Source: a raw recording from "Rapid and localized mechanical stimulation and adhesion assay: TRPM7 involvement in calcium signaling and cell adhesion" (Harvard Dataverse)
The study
The authors vibrate the soft gel beside single human umbilical vein endothelial cells (HUVECs) with a glass probe and image intracellular calcium. One series varies the gel coating; the other compares siRNA against the ion channel TRPM7 with non-targeting siRNA. Cell adhesion is measured separately.

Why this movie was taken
It is one of many recordings in the siRNA series, collected because cells vary; this cell received TRPM7 siRNA 2 days earlier. It sits on fibronectin-coated 20 kPa polyacrylamide at 37 °C and expresses Cameleon, an ECFP/YPet FRET calcium sensor. Left: DIC. Right: same field, YPet/ECFP ratio (higher = more calcium), log scale from blue (1.5 or less) through cyan, green and yellow to red (5 or more). Brightness follows sensor fluorescence; colour in dim areas is unreliable. 40x widefield; pixel size not recorded (about 0.4 µm, inferred). There are 18 unevenly spaced frames over 478 s: every 30 s to 150 s (frames 1-6), every 6 s from 244 to 268 s (frames 7-11), then every 30 s. The stimulus falls in the gap between frames 6 and 7: the probe was set about 6 µm from the cell edge, briefly vibrated (about 207 Hz) and lifted. The vibration is not filmed and the probe position is not logged. Ratio channels were smoothed and background-subtracted, without bleach or drift correction.

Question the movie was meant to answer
Does calcium in a TRPM7 siRNA-treated cell differ before and after local gel vibration, and if so where and when?

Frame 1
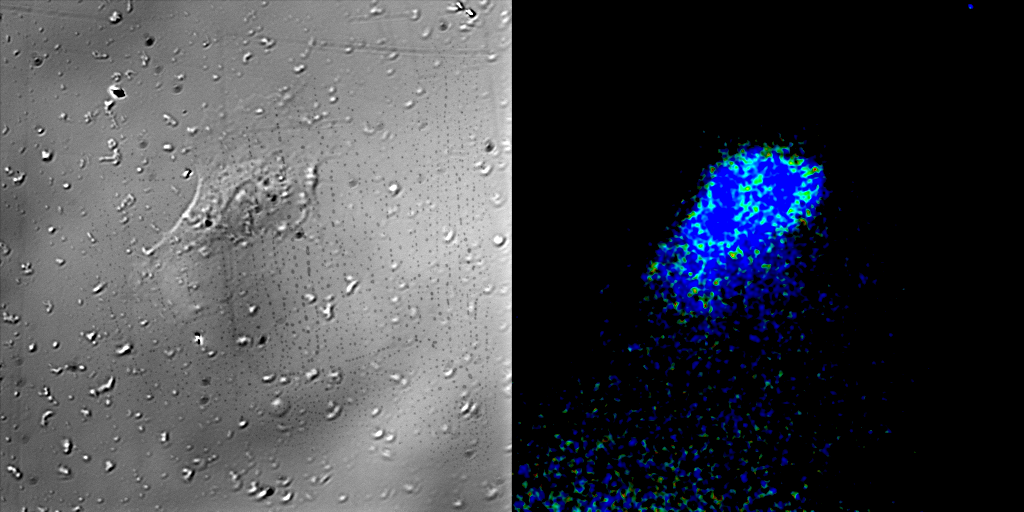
A single endothelial cell is resting on fibronectin-coated gel, held by integrins that link the matrix to its contractile actin cytoskeleton. The smooth, inward-curving edge running to a pointed tip suggests actin bundles under tension between anchored adhesions. Organelles crowd the thick, granular body around the nucleus, while the sensor signal extends past it beside the tip, so a thin lamella that DIC barely resolves probably spreads there.

Endothelial cells keep cytosolic calcium near 100 nM by pumping it into the ER and out across the plasma membrane. Force on adhesions can open calcium-permeable channels, and IP3 receptors can add calcium from the ER. TRPM7, a calcium- and magnesium-permeable channel fused to a kinase, is one candidate for the entry step. Vibrating the gel tests whether a cell treated with TRPM7 siRNA still responds, though this frame cannot show how much channel remains.

Cameleon reports low calcium now: the ratio is near the bottom of the scale through most of the body, with no coherent wave or hot spot, consistent with an unstimulated cell. The fine mottling and higher values at the dim rim are probably ratio noise, as is the scattered signal beyond the cell, so neither is evidence of local calcium entry.

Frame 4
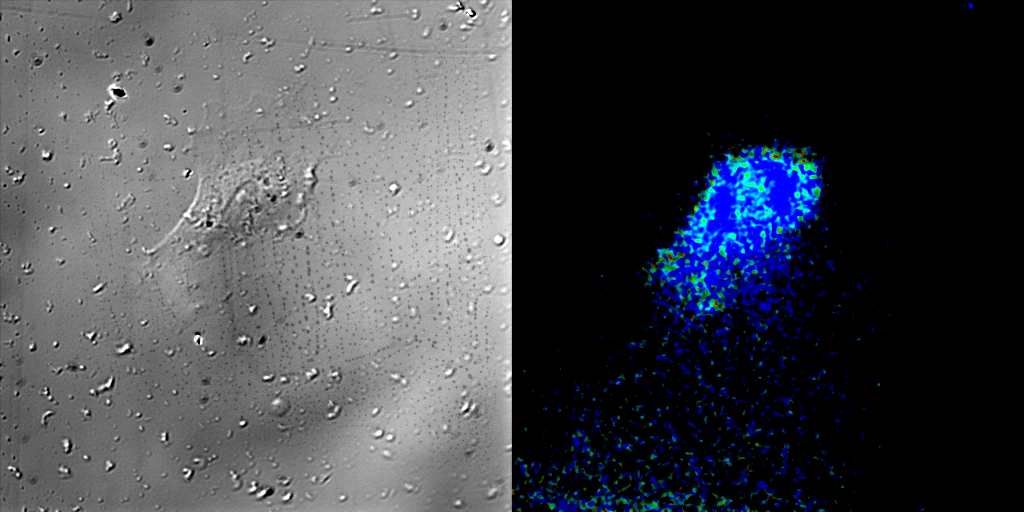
The cell is holding its resting calcium steady, still before any stimulus. By the recording schedule this frame is at 90 s, and the average Cameleon ratio of the thick body stays within about 1% throughout, so leak into the cytosol is probably being matched by SERCA pumps refilling the ER and by export across the plasma membrane. Endothelial cells can fire spontaneous IP3-driven spikes, but none appears here, although one shorter than the 30 s between frames could be missed.

A slightly higher ratio sits between the two lowest patches in every frame. It overlies what is probably the nucleus, so it looks like a standing difference between compartments rather than calcium entry. The high specks in the thin region by the tip lift its average about 5% in this frame only, which is small and unsustained.

The curved edge and tip nearly hold, suggesting balanced adhesion and tension there. The opposite, far edge has drawn in by just under 1 µm (using the inferred pixel size), an early sign of slow retraction. This quiet cannot be credited to TRPM7 siRNA, since untreated endothelial cells can also rest this way.

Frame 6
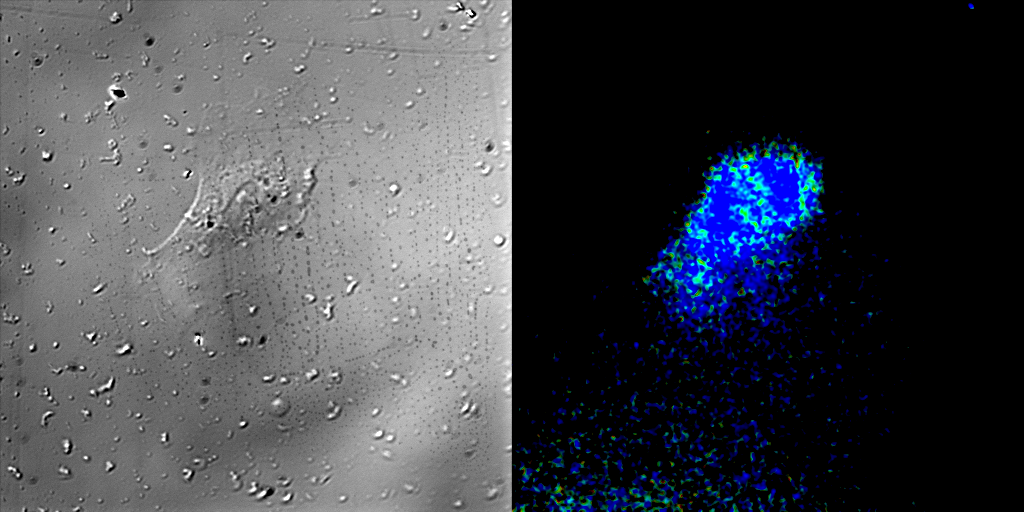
The cell reaches its last recorded frame before the stimulus, at 150 s by the recording schedule, still at rest. Cameleon's average in the body stays within about 1% of its earlier value, and nothing rises, spreads or persists over these 60 s, so calcium leak and removal still appear balanced. The lowest-ratio areas look slightly broader, but the shift is about the size of the flicker between frames, so this is not evidence of calcium being cleared.

The high specks in the thin region by the tip have thinned and changed places, as noise in dim sensor would, rather than staying put like a lasting entry site.

The curved edge and tip nearly hold position. The far edge continues its slow retraction and is now about 1.2 µm inside its starting line. This began without any stimulus, so it is the cell's own movement, probably actomyosin pulling in a weakly anchored margin.

This is the baseline for judging the response. Because the vibration falls in the 94 s before the next frame, a brief calcium transient could begin and largely decay unseen.

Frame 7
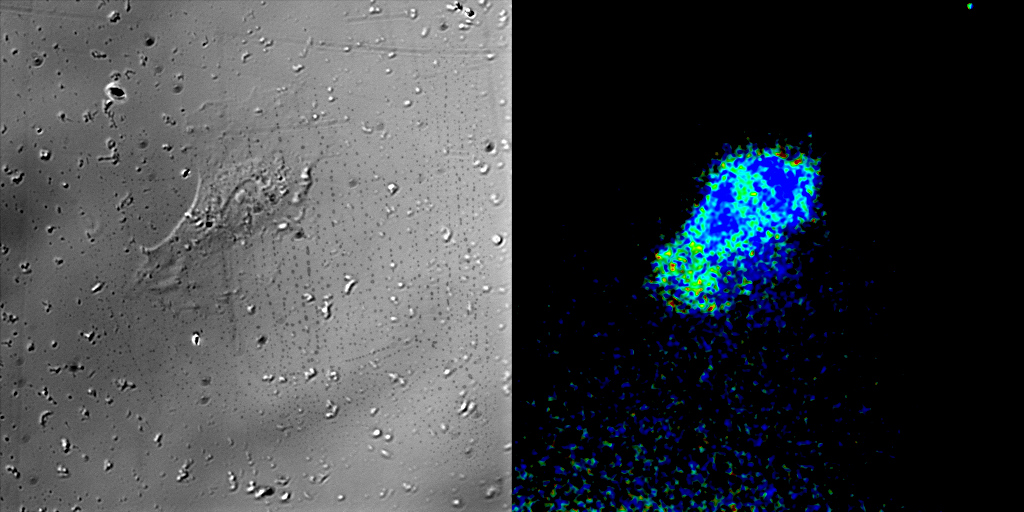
The cell now has raised calcium, strongest at one end. This is frame 7, the first after the vibration, at 244 s by the recording schedule, 94 s after the previous frame. In the thin region beside the pointed tip, Cameleon's average ratio has climbed from about 1.7 to 2.1, some 20-25%. The rise grades into the body, up about 6-9%, and is barely detectable at the far end. These are minimum sizes, because the scale cannot show ratios below 1.5.

Debris has vanished from one patch of gel only, just beyond this end's lamella, so the probe probably touched down there and strain was greatest where calcium is highest. In untreated HUVECs vibrated this way, chelating outside calcium abolished most responses, while emptying the ER or blocking phospholipase C left mainly local ones [PMC3203865]. Entry here, partly amplified by IP3-driven release, is therefore a reasonable guess, and the lamella's small volume would exaggerate it. TRPM7 siRNA does not prevent a rise, through residual TRPM7 or other channels. A spontaneous event is less likely but not excluded.

Ridges over the lamella resemble an arc over bare gel, so they may be floating material rather than deformation. The far edge has moved in by another 1 µm or so, though focus changed too.

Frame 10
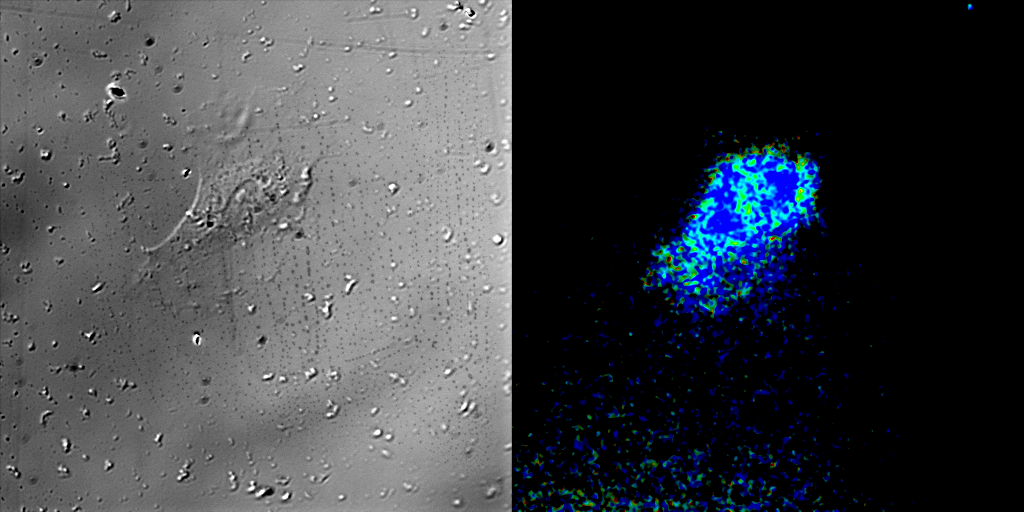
The cell is evening out and clearing the calcium it had gathered near its pointed tip. By the recording schedule these frames are 6 s apart. Cameleon's rise at the tip falls from over 20% to about 14% by 250 s and to roughly 8% by 256 s, about level with the body.

The body does not fall with it. Its nearer part eases slowly, the part beyond the nucleus stays 8-9% up until 256 s, and the extreme far end goes from about 2% to 9% between 244 and 250 s, so calcium reaches the whole cell, weakly and late at that end. Diffusion from the tip would even out the gradient, but buffered calcium crosses a cell this long slowly, so weak ER release along the way may help. Entry at the tip has probably slowed or stopped, leaving SERCA and plasma-membrane pumps to work; by 262 s the body too is falling, to about 5% above rest. Whether TRPM7 siRNA limited the response's size, spread or duration cannot be judged from this cell alone.

The curved edge and far edge stay put over these seconds. The ridges drift off the tip, across the body and beyond the cell, as a floating object would; the raised ratio does not travel with them, so the object did not create the signal.

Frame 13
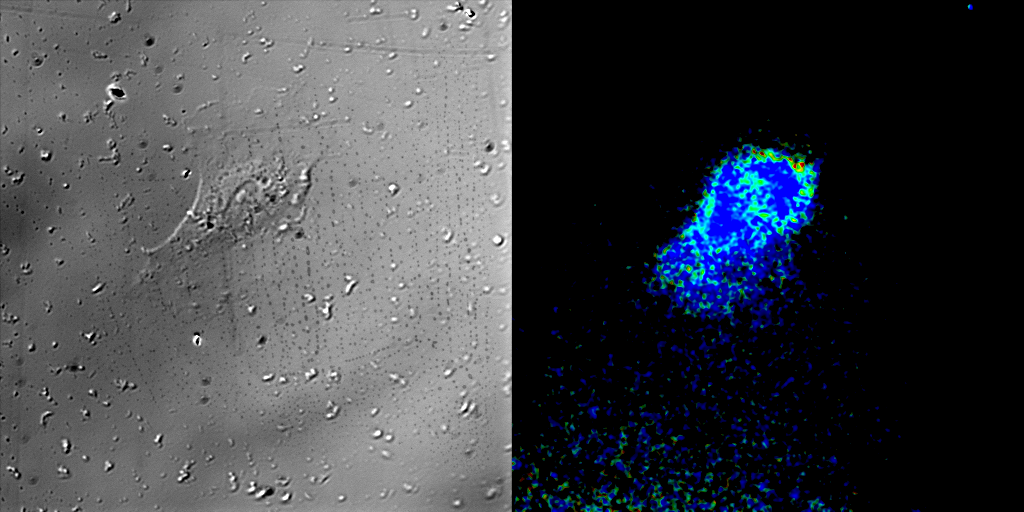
The cell finishes its recovery here. By the recording schedule this interval runs from 262 to 328 s. Cameleon's average in the body is still about 5% above the pre-stimulus level through 298 s and settles to about 3% by 328 s, while the tip falls back to its starting value. The body therefore clears more slowly than the tip, as expected where a thick cytoplasm receives calcium from its neighbour and has less membrane per volume to pump it out. No second rise appears, so there is no sign of repeated IP3-driven release, although a brief spike between the 30 s frames could be missed.

The far end's rim reads higher in the last frame only. Ratios at a dim, moving edge are easily distorted, so this is not yet calcium entry; persistence or inward spread would suggest it more strongly.

The curved edge and tip hold, while the far edge creeps inward by a further 0.3 µm or so, leaving a thin strand of cell on the gel. The last ridges move beyond the cell and disappear. The speed of recovery cannot be credited to TRPM7 siRNA without controls.

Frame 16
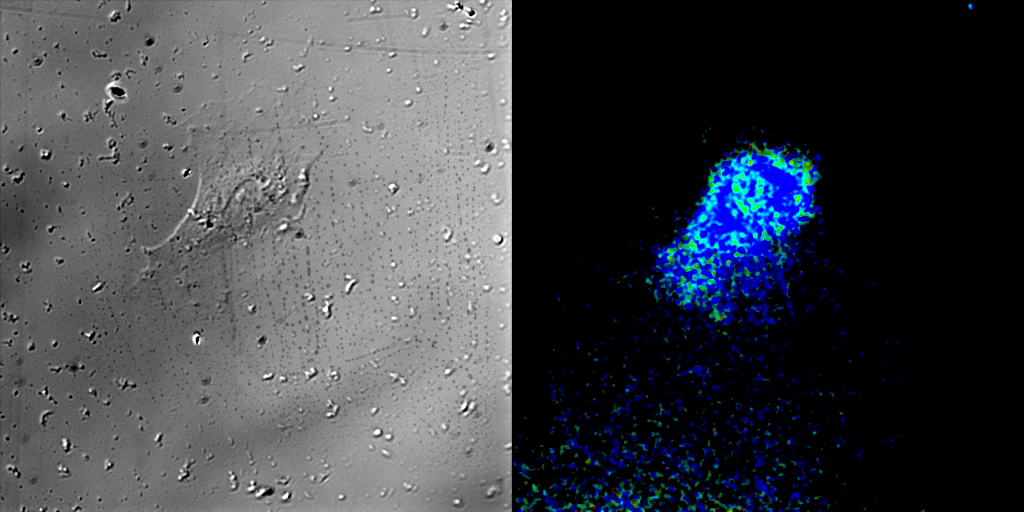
The cell is keeping its calcium near rest, now about 174 s or more after the vibration. By the recording schedule this interval lasts 90 s. Cameleon's average in the body stays flat, about 3% above its level before the stimulus, with the two lowest patches on either side of the probable nucleus unchanged. SERCA and plasma-membrane pumps therefore probably balance leak again. The small offset could be slightly raised calcium, but the focus change that came with the stimulus or a slow sensor drift would give the same, so it is not evidence of sustained entry.

The region beside the tip has a few more mid-scale specks than at the start. They move between frames and never merge into the coherent rise seen just after vibration, so noise in thin, dim cytoplasm is the simplest reading.

The far rim's higher ratio weakens and fluctuates without spreading inward, so it now looks more like an edge effect than calcium entry. That edge draws in by another 0.6 µm or so, with its sensor signal dimming, while the curved edge and tip hold: a slow local retraction rather than a general loss of adhesion. One quiet cell cannot tell us whether TRPM7 siRNA shortened the response.

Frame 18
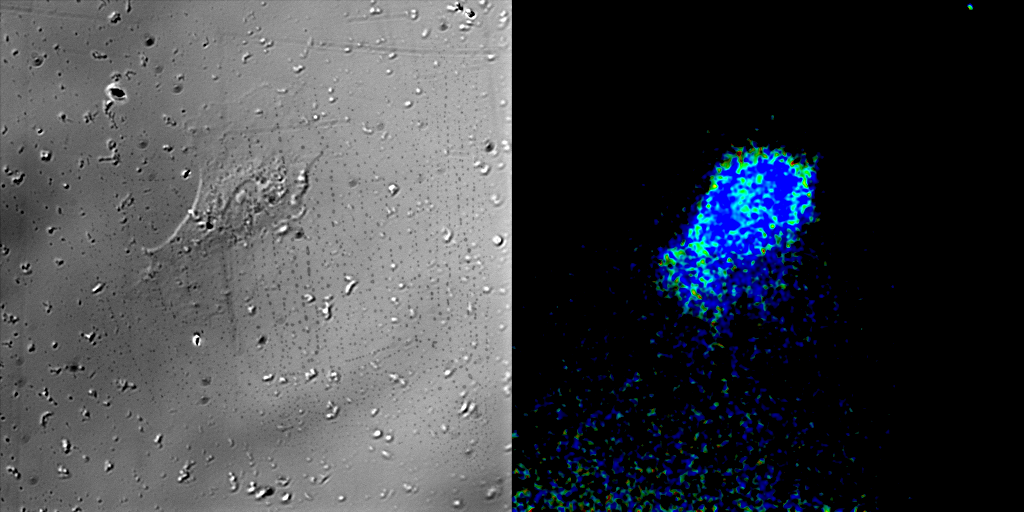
The cell ends the recording near resting calcium, 234 s or more after the vibration, with no second rise visible. Cameleon's average in the body does not change over this last minute, and specks beside the tip keep changing places without merging, so pumps probably still offset leak. The body remains about 3% above its level before the stimulus, an offset that focus or sensor drift could explain.

The far rim still reads a little high without spreading inward. It lies on a dim, receding margin, where a ratio can be persistently false, so persistence alone does not show entry; weak entry confined there cannot be excluded.

The curved edge has crept in by only 1-2 µm since the start and the tip stays anchored. The far edge ends about 3-3.5 µm inside its starting line, with a thin strand left behind like a retraction fibre. Because this withdrawal began before the vibration, it is not a response to it.

Overall, this TRPM7 siRNA-treated cell shows one calcium rise after stimulation, strongest at the tip and weaker across the body; the tip evens out within about 12 s and the body recovers within about 80 s. Its unseen peak and its dependence on TRPM7 remain unresolved without knockdown measurements and control cells.

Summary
This endothelial cell is anchored to fibronectin by adhesions joined to contractile actin, and it keeps cytosolic calcium low by pumping it into the ER and out across the plasma membrane. From 0 to 150 s (frames 1-6), Cameleon's average in the body varies by about 1%, so removal matches leak.

In the first frame after vibration (frame 7, labelled 169 s, 244 s by the recording schedule), calcium is up 20-25% in ratio in the thin region beside the pointed tip, 6-9% in the body and hardly at all at the far end. By 250 s the tip is falling while the far end has risen to about 9%; by 256 s tip and body are level. The body then recovers by about 328 s, to within 3% of its starting level, and no second rise follows to 478 s. Entry near the tip, with diffusion and perhaps some ER release carrying calcium inward, fits this sequence, but the movie cannot separate them.

The curved edge moves by only 1-2 µm. The far edge slowly retracts by about 3-3.5 µm, starting before the stimulus.

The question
Yes for before and after. Frames 1-6 are quiet; frame 7 shows a rise strongest beside the tip; frames 8-9 show it evening out across the cell; frames 10-13 show recovery; frames 14-18 stay near rest. Debris vanished between frames 6 and 7 only from a patch of gel just beyond this end, so the probe was probably there and the largest rise lies on the stimulated side. A drifting object and a focus change do not explain the rise: the signal does not follow the object, and it fades while the new focus stays.

The onset and peak fall in the 94 s gap, so frame 7 may catch only a tail, and a coincident spontaneous event cannot be strictly excluded. What TRPM7 contributes cannot be told. Three other TRPM7 siRNA cells in the dataset range from a cell-wide rise of roughly 60-90% (same dish), through about 11-17%, to a slow drift without a clear step; two non-targeting cells show a 29-65% cell-wide rise and a one-ended rise like this one. The two treatments overlap.

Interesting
1. Calcium starts steeply graded from the stimulated end and flattens within about 12 s. A non-targeting cell (2011-05-11_NONTARG-D1-C7) does the same but goes further: about 30% at one end becomes nearly 20% throughout, lasting minutes. Untreated HUVECs in an earlier vibration study responded globally in 80% of cases and locally in 20%, and blocking ER release made local responses the majority [PMC3203865]. This cell may have had entry too weak to recruit much ER release. In human mesenchymal stem cells, TRPM7 siRNA reduces force-induced entry [PMC4337650], so knockdown is one possible reason, but so is ordinary variation. Confidence: high for the gradient, low for the cause. Test: image through the stimulus in many cells of each treatment, with knockdown measured per dish and calcium-free medium or ER depletion.

2. The body recovers more slowly than the tip, over about 80 s, and stays about 3% above its starting level. The slow phase could be calcium diffusing in or slower clearance in a thick region; the lasting offset could be focus or sensor drift. Confidence: moderate for the slow phase, low for the offset. Test: raw ECFP and YPet traces against unstimulated cells.

3. The far end looks more pointed late in the movie because its edge retracts and leaves a thin strand, not because it protrudes. The high-ratio rim sits on this receding, dimming margin, so it is probably mostly edge noise. Confidence: high for retraction, low for any link to calcium. Test: membrane and adhesion labels with a calcium-insensitive sensor.

